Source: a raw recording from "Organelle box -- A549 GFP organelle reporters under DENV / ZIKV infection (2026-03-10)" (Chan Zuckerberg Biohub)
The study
Live human A549 lung adenocarcinoma cells, each well carrying one GFP-tagged organelle marker, were imaged every 6 h under four conditions: two uninfected replicate wells, Dengue virus and Zika virus. The collection allows organelle appearance to be compared with and without infection.

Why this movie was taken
It is one of 32 uninfected control fields (wells A1 and B1) for the NPM1 marker; this field is from well A1. No virus was added. Left panel: GFP-tagged NPM1, a nucleolus marker, shown as the archive's maximum projection, which may not span the whole cell depth. Right panel: label-free phase of the same field, one plane. Spinning-disk confocal, 0.353 µm per pixel. Four frames, at 0, 6, 12 and 18 h after the first frame. Contrast is fixed, with gamma 0.7; the brightest parts can saturate. Bleaching, drift and focus are uncorrected. Cells can move, divide or detach unseen between frames, so following individuals is uncertain. Fields of one well may overlap and are not independent replicates. The field was not chosen for what it shows and may be uneventful.

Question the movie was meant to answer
Without virus, what do the NPM1-GFP signal and the number, shape and arrangement of the cells look like over 18 h, and does anything change?

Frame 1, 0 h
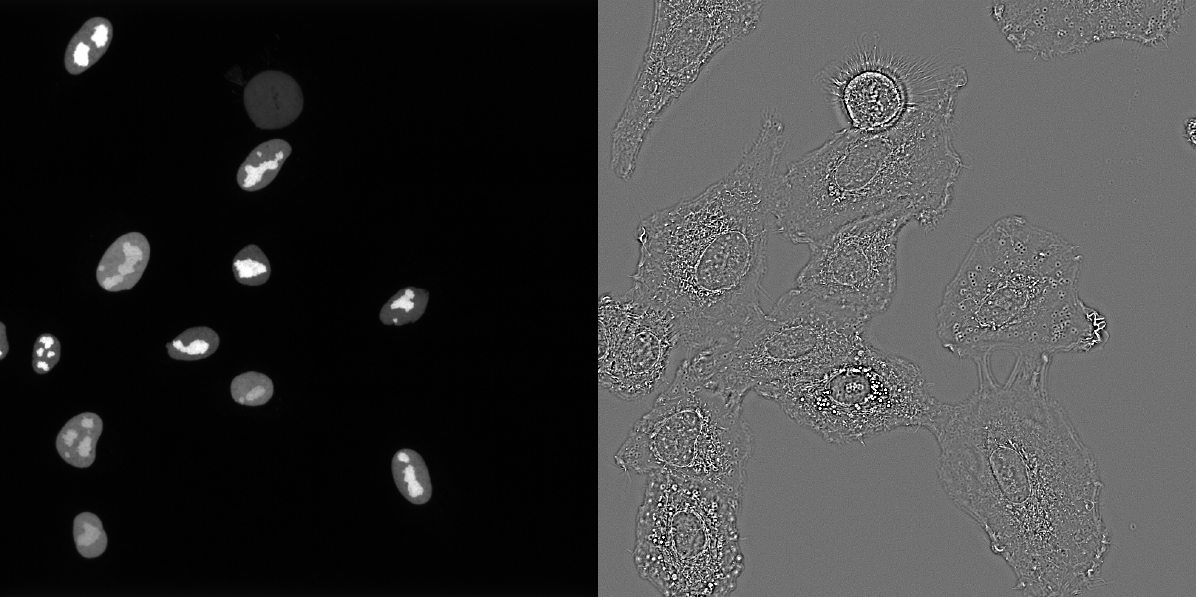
These A549 cells carry GFP on NPM1, an abundant protein of the nucleolus's outer granular component, where ribosomal subunits are assembled. In other work, NPM1 pentamers condense with rRNA and arginine-rich proteins while exchanging with the nucleoplasm, so its distribution reflects both ribosome production and nucleolar stress. This virus-free well sets the baseline for spread, division and nucleolar form against which Dengue and Zika effects can be judged.

The culture is sparse and cycling. About a dozen interphase nuclei are in view, in mostly flat, spread cells with open space around them. Most concentrate NPM1 in one large, irregular, lobed nucleolus, probably fused from smaller ones; one small nucleus holds several separate bodies. Four nuclei show weaker nucleolar enrichment over a relatively bright nucleoplasm. That could mean different tag expression or partial NPM1 release, and saturation of the brightest nucleoli limits comparison.

One cell is in mitosis, probably metaphase: it has rounded up on radiating retraction fibres, and NPM1 fills its whole volume around a dark central bar, which fits a chromosome plate seen edge-on. Its nucleoli have disassembled, as expected when mitotic kinases halt rRNA transcription, and the dimness fits NPM1 diluted through the cytoplasm.

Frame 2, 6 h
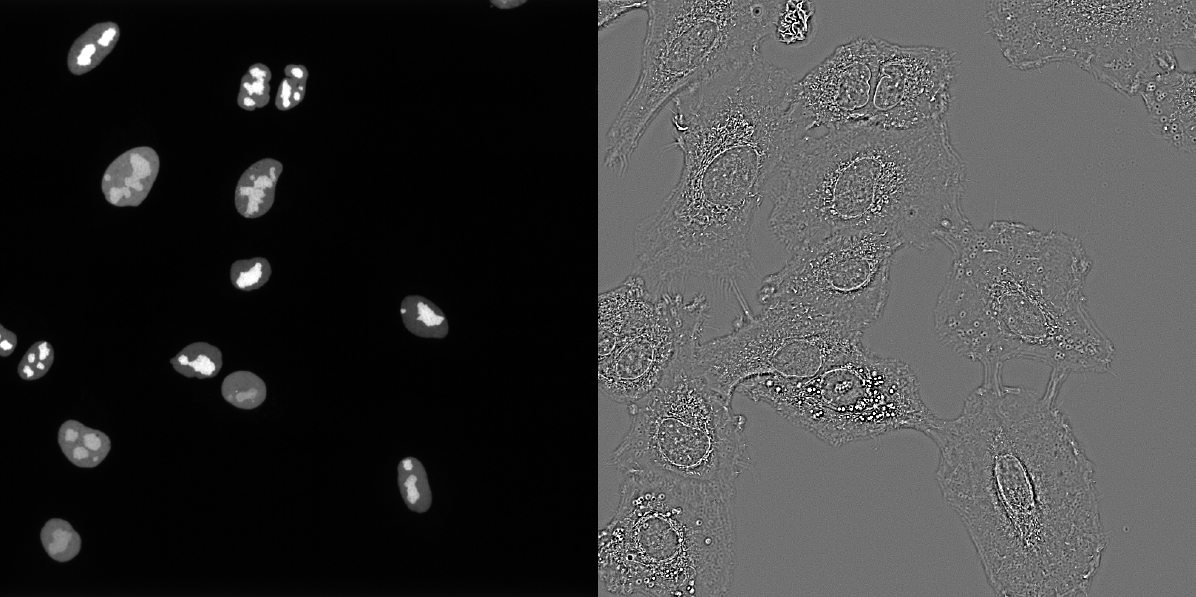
The rounded cell has completed mitosis: two small, closely paired nuclei now occupy its place, in daughters that have flattened back onto the substrate with a boundary between them. NPM1 has returned from the whole-cell pool into these nuclei, and their nucleoli are as bright as their neighbours', which supports dilution as the reason for the mitotic dimness. The sisters differ: one has already gathered most of its NPM1 into one lobed mass with a smaller body beside it, while the other holds about four separate bodies. In other human cells nucleoli re-form at many rDNA clusters and fuse over hours (PMC6879204), so the sisters may have fused to different extents within 6 h. The small nucleus noted earlier still has four bodies too, so fusion can take longer than 6 h, if it is also recently divided.

The cell just below the daughters has changed differently: its nucleus is about a tenth larger, and its nucleolus is more branched and about a fifth less bright, yet the nucleus's summed NPM1 signal is unchanged. That fits nuclear flattening, growth or redistribution better than loss. The lower-right cell's nucleolus also dims by about a fifth, but its nucleus looks smaller and its summed signal falls by a third; a projection that misses part of the depth could contribute. Several neighbours stay bright, arguing against general bleaching. The four weakly enriched nuclei remain so, suggesting a lasting cell-to-cell difference.

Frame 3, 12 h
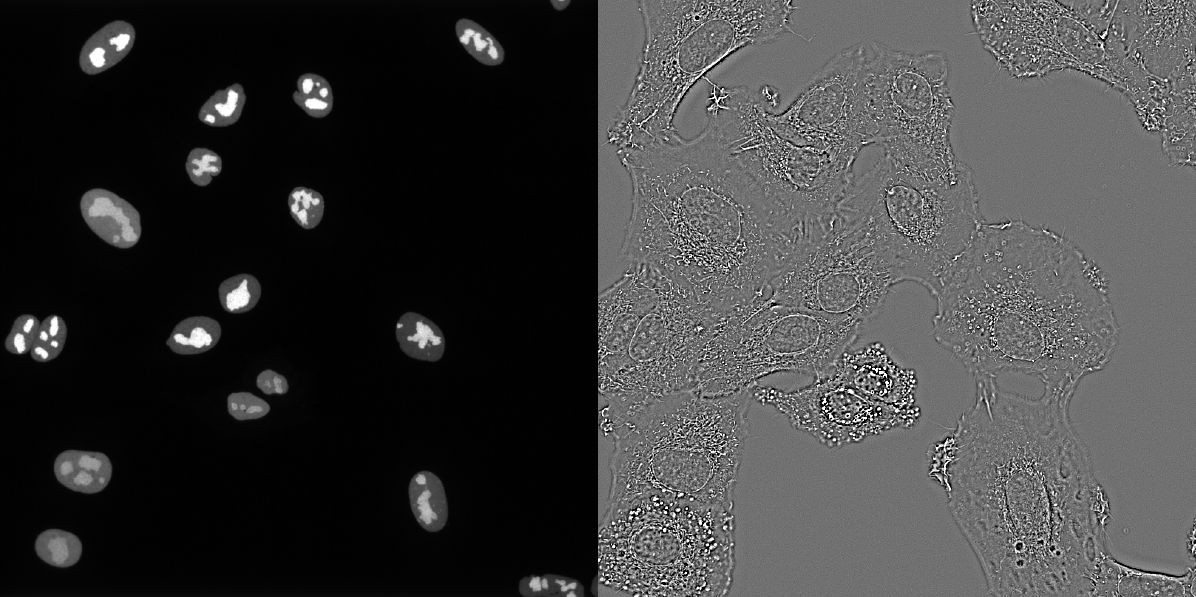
The culture is still proliferating: two more cells have probably divided, though mitosis itself fell between frames. The cell with the enlarged nucleus and dimmer, branched nucleolus is replaced by two smaller nuclei, already well separated in spread cells. Growth toward division therefore now best explains its change at 6 h. Both presumed daughters hold one moderately bright, highly branched nucleolus.

The granule-rich cell with weak NPM1 enrichment now shows two small, unequal nuclei with a boundary between them and granules around each, so division is more likely than nuclear splitting. The pair is still compact with a rough edge, as recently divided cells not yet respread would be, although stress is not excluded. Both nuclei remain weakly enriched, so the state probably passed through mitosis. Weak nuclei here have dimmer nucleoli but a brighter nucleoplasm, and their summed signal overlaps that of their neighbours. A lasting difference in how NPM1 partitions therefore fits better than the amount of tag alone.

The earlier daughters have moved apart but keep the nucleolar layouts they had at 6 h, one large mass plus a smaller body in one and four bodies in the other, so no fusion is evident between them. The small nucleus near the edge has also kept its four bodies. The lower-right nucleolus is now about 30% dimmer than at 0 h, and dark, vacuole-like bodies have appeared beside its nucleus. Other undivided neighbours remain bright, and cells have entered at the edges.

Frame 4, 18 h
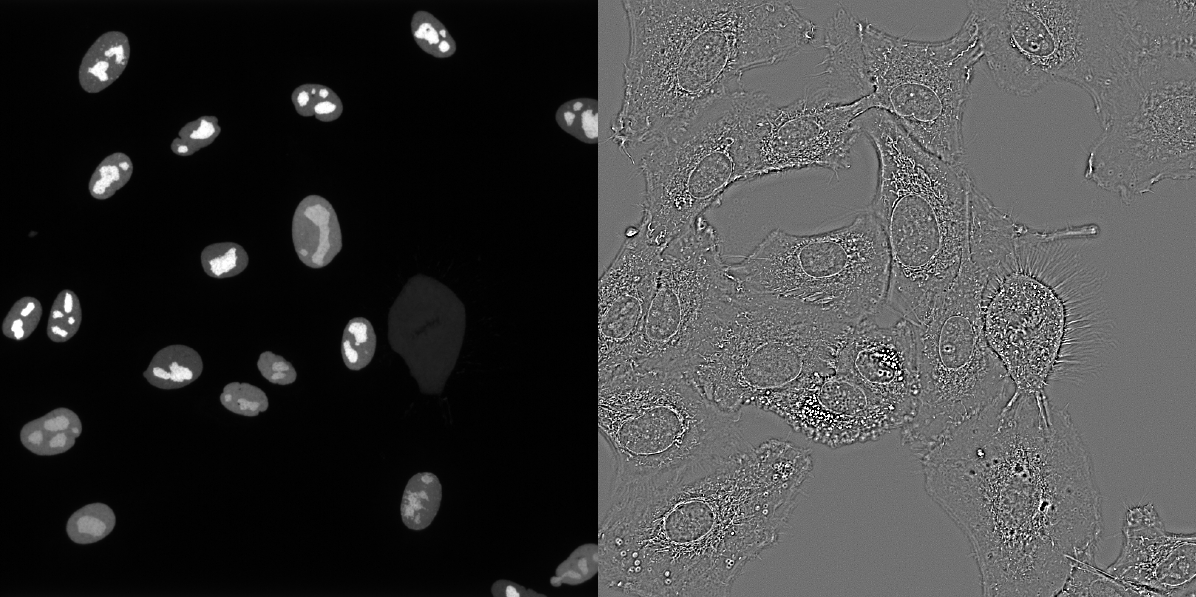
The culture keeps cycling: another cell has entered mitosis, probably metaphase. The broadly spread cell on the right has drawn in and partly rounded on a fringe of retraction fibres. Its bright, branched nucleolus has disassembled, leaving dim NPM1 throughout the cell around a faint dark bar, probably the chromosome plate. This repeats the 0 h state, so the loss fits cell-cycle disassembly and dilution rather than damage.

The granule-rich pair has flattened and both nuclei have grown, as expected of daughters respreading after division. Both remain weakly enriched. The other granule-rich cell, near the lower left, seems to have lost most of its granules while its nucleus stays weakly enriched, so granules and weak enrichment can separate.

The presumed daughters of the second division seem to have moved about 100 µm apart. Each has turned one branched network into two thicker, smoother bodies, so the nucleoli have compacted and partly separated rather than fused. The first daughters and the left-edge nucleus keep their layouts, perhaps because chromatin holds the bodies apart; in simulations the chromatin network slows nucleolar fusion (PMC8613291). A large, weakly enriched nucleus seems to have migrated across the group with its curved nucleolus intact.

The lower-right nucleolus has gone further the other way: it is ragged and about half as bright as at 0 h, with NPM1 still confined to the nucleus of a flat cell. It may be preparing for mitosis or stressed. This is one cell's change; overall NPM1 brightness shows no general shift over 18 h.

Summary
These A549 cells concentrate NPM1 in the nucleolus, where ribosomal subunits are assembled, and lose that pattern temporarily when they divide. At 0 h one rounded cell, probably in metaphase, held dim NPM1 throughout its volume. By 6 h it had become two daughters with bright nucleoli, one with a large mass plus a smaller body and one with about four bodies, so NPM1 had returned to the nuclei and nucleoli had re-formed. By 12 h two more cells had probably divided unseen: a neighbour whose nucleus had enlarged and nucleolus dimmed by 6 h, and a granule-rich cell with weak NPM1 enrichment. By 18 h the right-hand cell had entered mitosis, repeating the dispersed state. Between divisions nucleolar layouts mostly persisted: the first daughters and a left-edge nucleus kept their bodies, while the second daughters' branched nucleoli compacted, each into two thicker bodies. One lower-right cell instead lost about half its nucleolar brightness over 18 h and its nucleolus became ragged. Cells also migrated and exchanged neighbours. Condensation kinetics and rRNA transcription, known from other work, probably underlie the cycle, but neither was measured here.

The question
The movie answers it partly. Without virus, interphase NPM1 stays nuclear and mostly nucleolar in all four frames, with persistent cell-to-cell differences. Nuclei or mitotic cells in view rise from about 13 (0 h) to 15 (6 h) and about 20 (12 and 18 h), through division and entry at the edges. Cells stay mostly flat and spread, rounding at mitosis (0 and 18 h), and cover roughly 55% of the field at first and 75–80% at 18 h. The undivided nuclei that can be followed all look larger at 18 h than at 0 h. No culture-wide NPM1 shift or widespread death is evident: the median summed NPM1 per nucleus varies by less than a fifth, without a decline. Six-hour gaps, uncertain identities, saturation and a single field prevent a division rate or a quantitative baseline, and no infected cells are shown for comparison.

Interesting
1. Nucleolar dimming has no single outcome here. One nucleus enlarged and its nucleolus dimmed by about a fifth before dividing; the right-hand nucleus enlarged but dimmed only slightly before mitosis. The lower-right nucleus dims from 6 h and has a ragged nucleolus by 18 h, beside vacuole-like bodies. Late preparation for mitosis or stress could explain it. Enlargement alone does not predict division, because undivided nuclei grow too. Confidence is high for the lower-right dimming, low for its cause. Imaging every 10 min with a cell-cycle reporter would test it.

2. Weak NPM1 enrichment persists in several nuclei and apparently passes to both presumed daughters; such nuclei also occur in other virus-free fields. Their nucleoplasm is brighter and their nucleoli dimmer, with overlapping summed signal, so altered partitioning is likelier than a difference in tag amount alone, with moderate confidence. Two such cells were granule-rich at 0 h, and one seems to lose most granules without a change in enrichment. Sorted clones, total NPM1 staining and rRNA labelling would test this.

3. A left-edge nucleus and one daughter of the first division keep about four bodies for 12–18 h, although nucleoli in other human cells fuse over hours (PMC6879204). Chromatin may limit fusion, as simulations suggest (PMC8613291); confidence in persistence is high for the left-edge nucleus, in the cause low. Three-dimensional imaging with rDNA labels and chromatin perturbation would test it.

